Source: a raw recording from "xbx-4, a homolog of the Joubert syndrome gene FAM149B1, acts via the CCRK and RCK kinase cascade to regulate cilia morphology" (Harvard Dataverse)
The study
The authors examine XBX-4, the worm homolog of the Joubert syndrome protein FAM149B1, in sensory cilia. They film GFP-tagged XBX-4 in amphid, phasmid and AWA cilia of wild-type and dyf-18 mutant worms, for kymographs and particle velocity measurements. DYF-18 is the worm CCRK kinase.

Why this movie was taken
It is one of the dyf-18(ok200) mutant recordings of AWA, an olfactory neuron with its cilia in the head. The archive keeps all recordings, both those used for kymographs and those filed as not moving or discarded; which group this one belongs to is not stated. Grey is XBX-4::GFP, expressed from a gpa-4-derived AWA promoter (inferred from the file name); dendrites and tissue autofluorescence may also appear. Live head, single plane, one channel (488 nm), full field 512 x 512 px, 0.133 µm per pixel (about 68 µm across); 294 frames, 0.301 s apart, 0 to 88.1 s. No stimulus is recorded; age, immobilisation and orientation are unknown. Display is lightly smoothed with fixed contrast, gamma 0.5 and no bleach correction; the brightest spots may clip. The stack was probably motion-aligned, so shifting black edges and whole-image jumps or rotations can be artefacts. Structures out of the plane are not seen.

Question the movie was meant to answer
In a dyf-18 mutant, where is XBX-4::GFP in the AWA cilia, and does any of the signal move along them or not; if so, in which direction and how fast?

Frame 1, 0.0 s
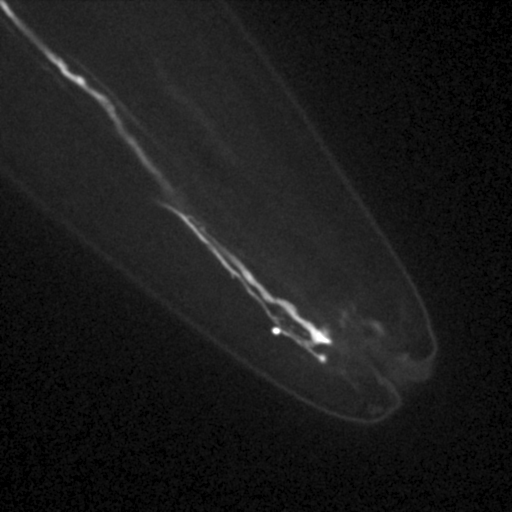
AWA is an olfactory neuron that sends a long dendrite to the nose, where it normally ends in a highly branched cilium packed with odour receptors. Intraflagellar transport (IFT) builds that cilium: kinesins carry cargo from the base toward the tips and dynein returns it. The kinase DYF-18 (CCRK) helps shape the cilium; in earlier work, AWA cilia lacking it grew very long and lost their branches. Here XBX-4::GFP shows where this Joubert-related protein resides without DYF-18, and whether it still travels along the cilium.

XBX-4 fills most of the visible process, with slightly brighter patches along the thinnest one. The dendrite enters from the posterior, leaves focus briefly, then appears to continue as a thick process ending in an intense swelling behind the nose tip, probably the dendritic ending, with the ciliary base in or near it. One thin process ends in a bright bulb. Another begins beside a very bright round deposit, where fine strands join it to the thick process, and runs far back beside the dendrite with only short spurs. That is consistent with an overgrown mutant cilium, although a second neurite could look similar, and XBX-4-filled processes also run back beside the dendrite in a wild-type recording. The bulb and deposit may be sites where XBX-4 accumulates. A single frame cannot separate moving from stationary protein.

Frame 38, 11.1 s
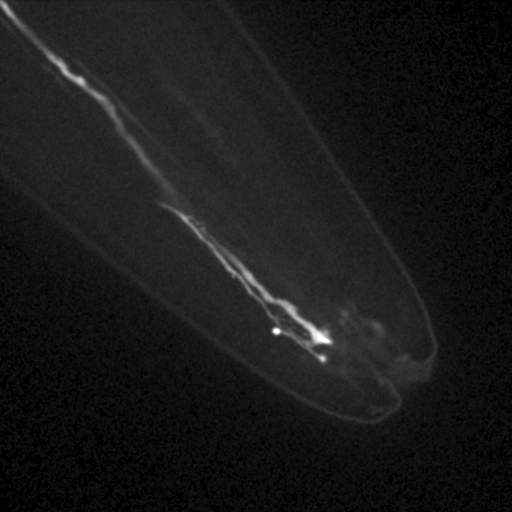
AWA is running two-way transport of XBX-4 along the long thin process. Brighter patches, probably IFT trains, enter beside the round deposit and run toward the posterior end at about 1.1 to 1.25 µm/s, one every 2 to 3 s; fainter ones return at roughly 1.5 to 2 µm/s. In other worm cilia the kinesin OSM-3 moves cargo at about 1.2 to 1.3 µm/s, and dynein returns it at 1.1 to 1.35 [PMC3112216] or about 1.7 µm/s [PMC5331336], so XBX-4 is probably riding ordinary IFT, with the posterior end as the tip. The trains come in along a strand about 2 µm long from the thick process, not out of the deposit. The ciliary base may therefore lie near that strand, several micrometres behind the swelling.

XBX-4's large stores hold still meanwhile: the swelling at the presumed dendritic ending, the round deposit and the terminal bulb keep their place and shape, and the long process neither extends nor retracts. These are not cargo in steady transit. They more likely hold trapped or slowly exchanging protein, although balanced arrival and departure would look the same, especially where the signal clips.

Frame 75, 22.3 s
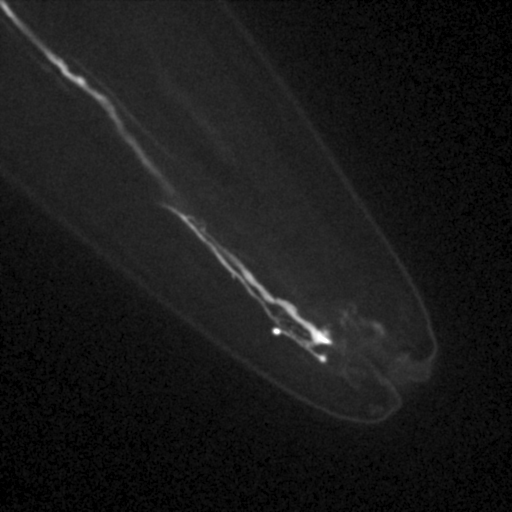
AWA keeps XBX-4 trains moving along the long process in both directions. From 11 to 22 s, patches leave the strand beside the round deposit and run toward the posterior end at about 1.1 to 1.25 µm/s; one that entered at about 4.5 s takes some 17 s to cover nearly 20 µm. Fainter patches run the other way, including one that leaves near the posterior end at about 16 s and returns at roughly 1.5 µm/s. Trains that persist over such distances suggest that the process contains a continuous microtubule track and that XBX-4 stays attached for most of the trip, as expected for a cilium.

XBX-4's large stores do not share this movement. The presumed dendritic ending, round deposit and terminal bulb keep their positions, as do the spur on the long process and the varicosity farther back in the dendrite. This favours protein that is retained or exchanging slowly there, although bleaching and clipping would hide modest turnover. The faint strands between the two processes look slightly different, and a dim speck there is no longer visible; like the changing tissue near the mouth, this probably reflects small focus shifts rather than branch growth.

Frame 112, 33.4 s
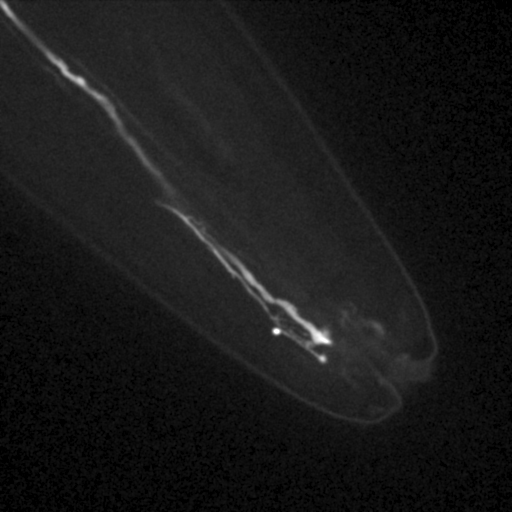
AWA continues to move XBX-4 along the long process at an unchanged pace. From 22 to 33 s, trains run toward the posterior end at about 1.05 to 1.15 µm/s in its posterior half and 1.3 µm/s nearer the round deposit, and fainter trains return. The difference between the two stretches recurs between trains, so it probably belongs to the track or the motors on it rather than to any one patch. In rod-like worm cilia a slow and a fast kinesin share the work and trains speed up toward the tip [PMC3112216]; this process shows no such slow first stretch, at least beyond the entry strand.

The reach of the posterior end fluctuates by up to almost 1 µm, extending within about a second as a train arrives. XBX-4 delivery is thus lighting the faint end, and no growth needs to be invoked. A side projection near the round deposit is clearer while the older spur looks less distinct, probably from a small focus shift. The presumed dendritic ending, deposit and terminal bulb keep their spacing for about 33 s, which still favours retained or slowly exchanging protein in those stores.

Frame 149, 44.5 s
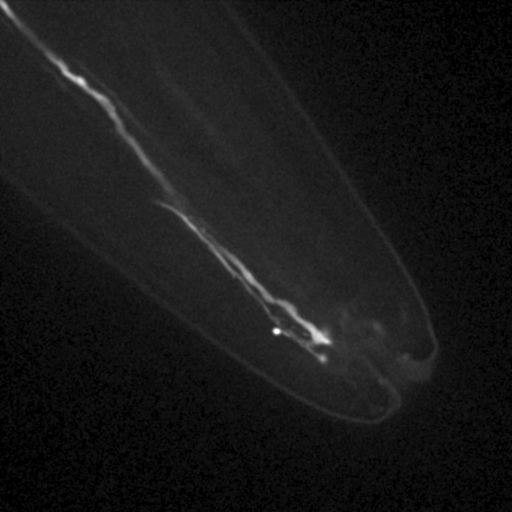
The head tips slightly through the focal plane while XBX-4 transport carries on. The terminal bulb dims by about 30% over this interval and the dendrite just behind the long process brightens by more than a third, with a quick step between about 38 and 40 s on top of slower drift. Opposite changes at two depths fit a small head movement or stage shift, not XBX-4 leaving the tip. The side projection near the round deposit and the thin wavy strand beside the long process fade with the same shift, which argues against growth.

Along the long process, XBX-4 trains still run toward the posterior end at about 1.15 µm/s, and 1.3 µm/s nearer the deposit, with fainter ones returning. Transport is therefore sustained rather than a burst at the start of recording. The presumed dendritic ending, round deposit and terminal bulb keep their positions about 44 s into the recording, so these stores behave differently from the moving pool.

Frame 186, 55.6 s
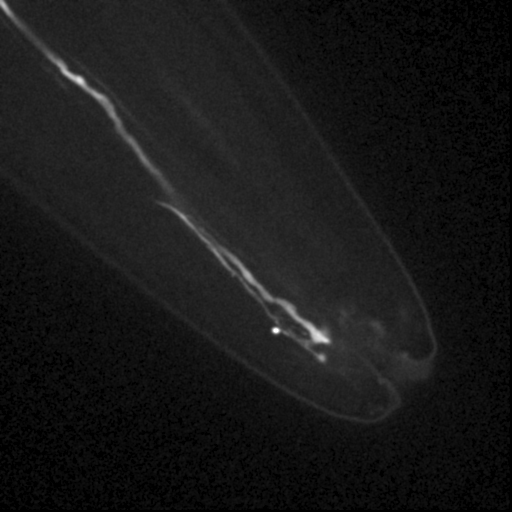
AWA sustains XBX-4 transport for a fifth interval. Trains run along the long process toward its posterior end at about 1.2 µm/s, and weaker trains come back toward the round deposit, faster. The returning signal is clearer in the posterior half and is outweighed by the outgoing trains closer to the entry strand. Part of the returning XBX-4 may leave its trains or spread into smaller ones on the way, though overlap with brighter outgoing trains would also hide it.

The large stores stay apart from this traffic. The presumed dendritic ending, round deposit and terminal bulb shift together by only about 0.1 to 0.2 µm and keep their spacing, as expected if the nose moved slightly or alignment was imperfect. No comparable train is detected in the thick process, in the dendrite or between deposit and bulb, where patches half as bright as those in the long process would have shown. Directed XBX-4 transport at this strength is thus confined to the long process and its entry strand, as expected of a cilium. The posterior end shows no net extension.

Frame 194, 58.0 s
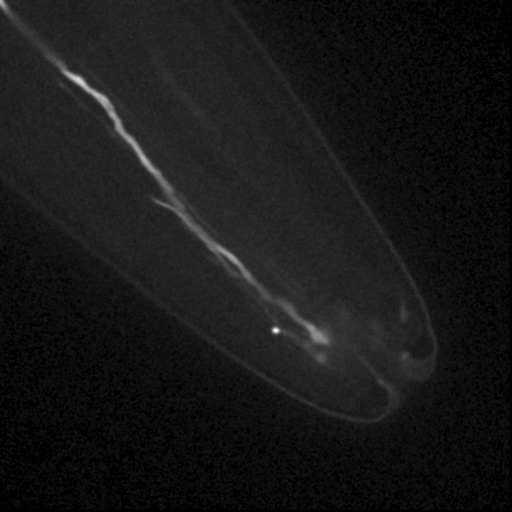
The head probably twitches or rolls, abruptly carrying AWA through the focal plane. XBX-4 trains run along the long process until about 57 s; then, between about 57.4 and 58.0 s, the presumed dendritic ending, terminal bulb and thin process blur and dim while the dendrite farther back brightens more than twofold and sharpens. Tissue around the mouth changes too, which GFP moving inside one neuron could not explain. The trains would cover less than 1 µm in that time, so this is neither transport nor loss from the tip. A brief head-muscle contraction is a likely cause, though stage drift is possible.

The new plane helps with the anatomy: the dendrite can now be followed across its former gap into the thick process, supporting the earlier inference that the two are continuous. The long process's posterior end reaches somewhat farther and a faint strand appears beside the dendrite, both better explained by depth than growth. The round deposit stays bright and in place, so it may lie at a different depth from the bulb, although clipping could hide defocus.

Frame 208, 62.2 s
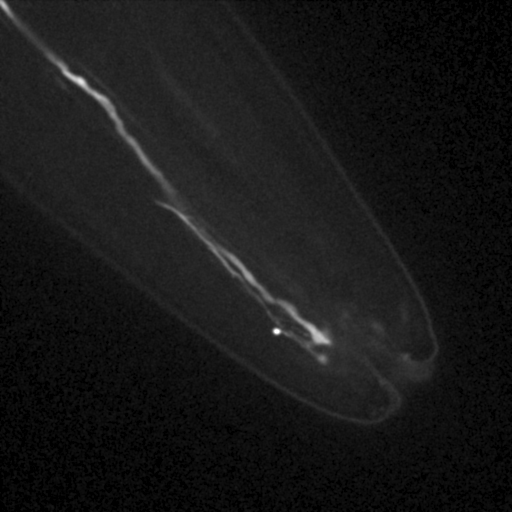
The head relaxes or drifts back toward its earlier depth, more slowly than it left: AWA holds the displaced plane until about 60 s, then returns over roughly 2 s. XBX-4 reappears along the thin process, and the presumed dendritic ending and terminal bulb sharpen, while the dendrite farther back fades where it nears the long process's posterior end. This reversal supports the depth explanation: the bulb had not lost its XBX-4. A fast departure and slower return would suit a muscle twitch followed by relaxation, but stage or focus drift is not excluded.

The long process and thick process separate again along their shared course, and the fine strands near the round deposit become visible. These regain focus together, over a stretch of many micrometres, rather than filling progressively from one end as arriving cargo would. The posterior end also loses most of its apparent gain, so it had not grown. XBX-4 trains cannot be followed through the front half of the process while it is out of focus, so this interval says nothing about whether transport paused.

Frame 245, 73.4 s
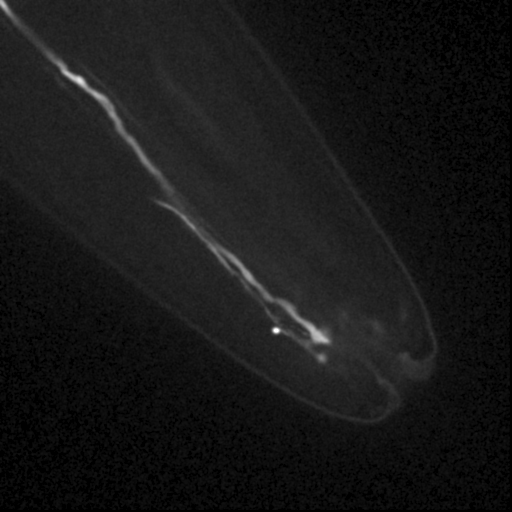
AWA is moving XBX-4 along the long process again as soon as the process is back in focus. Trains run toward the posterior end at about 1.15 to 1.25 µm/s, as before the head disturbance, and fainter ones return at about 1.6 µm/s in the posterior half. The disturbance therefore left no visible lasting effect on the motors or their track. The thicker stretch about 2 to 3 µm on the nose side of the spur at 73 s is one of these trains passing through, and another near the posterior end makes that end easier to follow, so neither change is growth.

The large XBX-4 stores stay put: the presumed dendritic ending, round deposit and terminal bulb shift together by only about 0.1 to 0.2 µm over these 11 s and keep their spacing. They hold the same arrangement as before the focal excursion, so retention or slow exchange remains the better reading for them. The bulb and ending stay dimmer than before it, partly because the plane has not fully returned and partly through bleaching.

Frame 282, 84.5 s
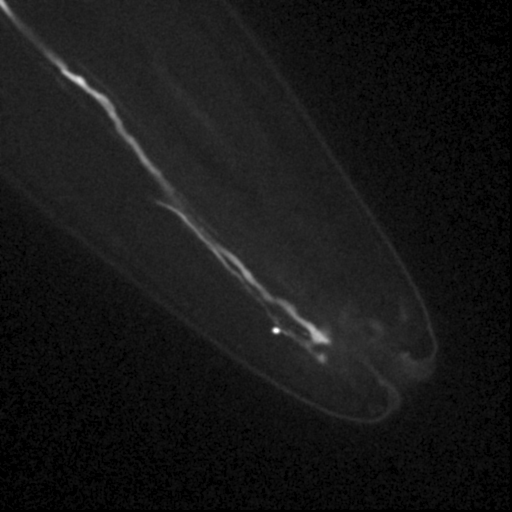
AWA continues two-way XBX-4 transport along the long process: trains run toward the posterior end at about 1.1 µm/s in the posterior half and about 1.35 µm/s nearer the entry strand, with fainter trains returning. The stretch near the spur that looked thicker evens out because its train has moved on posteriorly, as its neighbours do, not because protein there dispersed in place. The posterior end's visible reach falls back by a few tenths of a micrometre, within the range produced by trains coming and going.

The presumed dendritic ending, round deposit and terminal bulb hold their positions and spacing at about 84 s, nearly the whole recording. XBX-4 therefore exists here in two states, one carried along the long process and one retained or slowly exchanging in the stores, although balanced turnover, or turnover hidden by clipping, would look the same as retention. The process between deposit and bulb looks more beaded and the bulb less round, but no bead there moves steadily either way and the tissue around the mouth also changes, so a small focus shift is the likelier cause.

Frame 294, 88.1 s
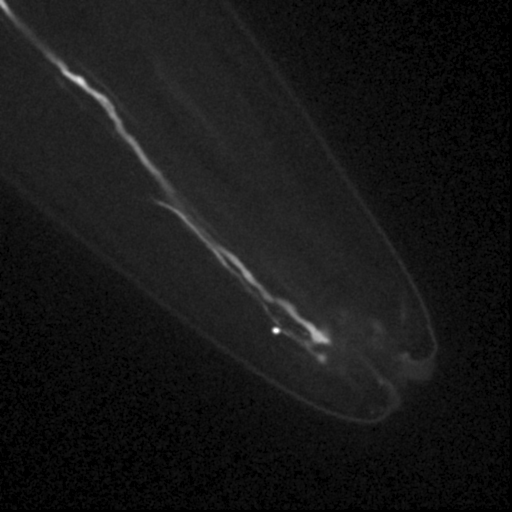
AWA ends the recording still transporting XBX-4: over these last 3.6 s trains move about 4 µm along the long process toward its posterior end, at about 1.15 to 1.25 µm/s, and a fresh bright one lies near the entry strand. The posterior end reaches only about 0.1 µm farther, with XBX-4 signal just arriving there, so growth is not shown. The large stores stay fixed. The bulb looks rounder and the process leading to it smoother, while tissue around the mouth fades, so slight focus change is likelier than cargo movement there.

Over 88 s, then, this dyf-18 mutant AWA carries XBX-4 both ways along the long process, outward at about 1.1 to 1.3 µm/s and back at 1.5 µm/s or more, while holding another pool in fixed accumulations. XBX-4 therefore does not need DYF-18 to move at IFT-like speed. Train number, load or speed could still differ from wild type, and this recording alone cannot show that losing DYF-18 causes the accumulations.

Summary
AWA receives odours through a cilium that is normally richly branched, built by motor-driven intraflagellar transport (IFT) from its base. In this dyf-18 mutant, XBX-4 fills the dendrite and thin processes near the nose, and part of it is moving throughout. Trains of XBX-4 enter the long thin process along a short strand from the thick process, run back beside the dendrite toward its posterior end, and weaker trains return. Another pool stays fixed in the swelling at the presumed dendritic ending, a terminal bulb and a round deposit, which keep their spacing from 0 to 88.1 s. A small focus step occurs at about 38 to 40 s. Between about 57.4 and 58.0 s the head apparently twitches or rolls, blurring the ending and bulb while sharpening the dendrite farther back; AWA returns toward its earlier plane between about 60 and 62 s, and transport is seen again at the same speed. By the end the ending and bulb have lost more than half their signal, but bleaching and incomplete return of focus explain this at least as well as protein loss. The posterior end's reach varies with arriving trains and with focus, so growth is not shown.

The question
The movie answers this well for the long process. XBX-4 moves along it in both directions: toward the posterior end at about 1.1 to 1.3 µm/s, one clear train every 2 to 3 s, with single trains crossing nearly 20 µm; and back at about 1.5 to 1.7 µm/s in the posterior half, apparently above 2 µm/s nearer the entry, where the weaker signal makes speed less certain. If the process is the cilium and the entry strand marks its base, these are anterograde and retrograde IFT. Other worm cilia show about 1.2 to 1.3 µm/s for OSM-3-driven trains and 1.1 to 1.7 µm/s for return [PMC3112216, PMC5331336]. No trains are detected in the dendrite, the thick process or between deposit and bulb; ones half as bright would have shown, weaker ones might not. The large stores do not move. The 57.4–62 s focal excursion is unsuitable for measuring transport. Without a matched wild-type measurement, no difference can be assigned to losing DYF-18.

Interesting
First, the trains enter the long process from the thick process several micrometres behind the swelling, not from the swelling itself or from the deposit. The ciliary base may lie there, with the swelling as the dendritic ending or periciliary membrane. I am confident of the entry point, less so of the base. At least 23 µm long and carrying two-way trains, the process is more likely an overgrown cilium than an ectopic neurite. In other AWA mutants, blocked IFT gives ectopic branches from the periciliary membrane [PMC11593760]; the bulb-tipped process could be such a branch, but that is a guess. A transition-zone marker, an axonemal tubulin marker and a z-stack would test both.

Second, the round deposit stays intense while the ending and bulb dim, and trains pass beside it without visibly feeding it. It could be a dense protein store, or membrane about to be shed, but clipping and depth could produce the contrast. I have low confidence in either reading. Bleaching the deposit alone and watching recovery would measure exchange; a membrane marker would test for a vesicle or bulge.

Third, XBX-4 is strong in the dendrite as well as the presumed cilium. Its entry may be weakly restricted, or overexpression may fill the cell. The distribution is clear, its cause uncertain. Endogenously tagged XBX-4 in wild type and dyf-18 mutants, with a base marker, would test this and allow train speed and frequency to be compared.

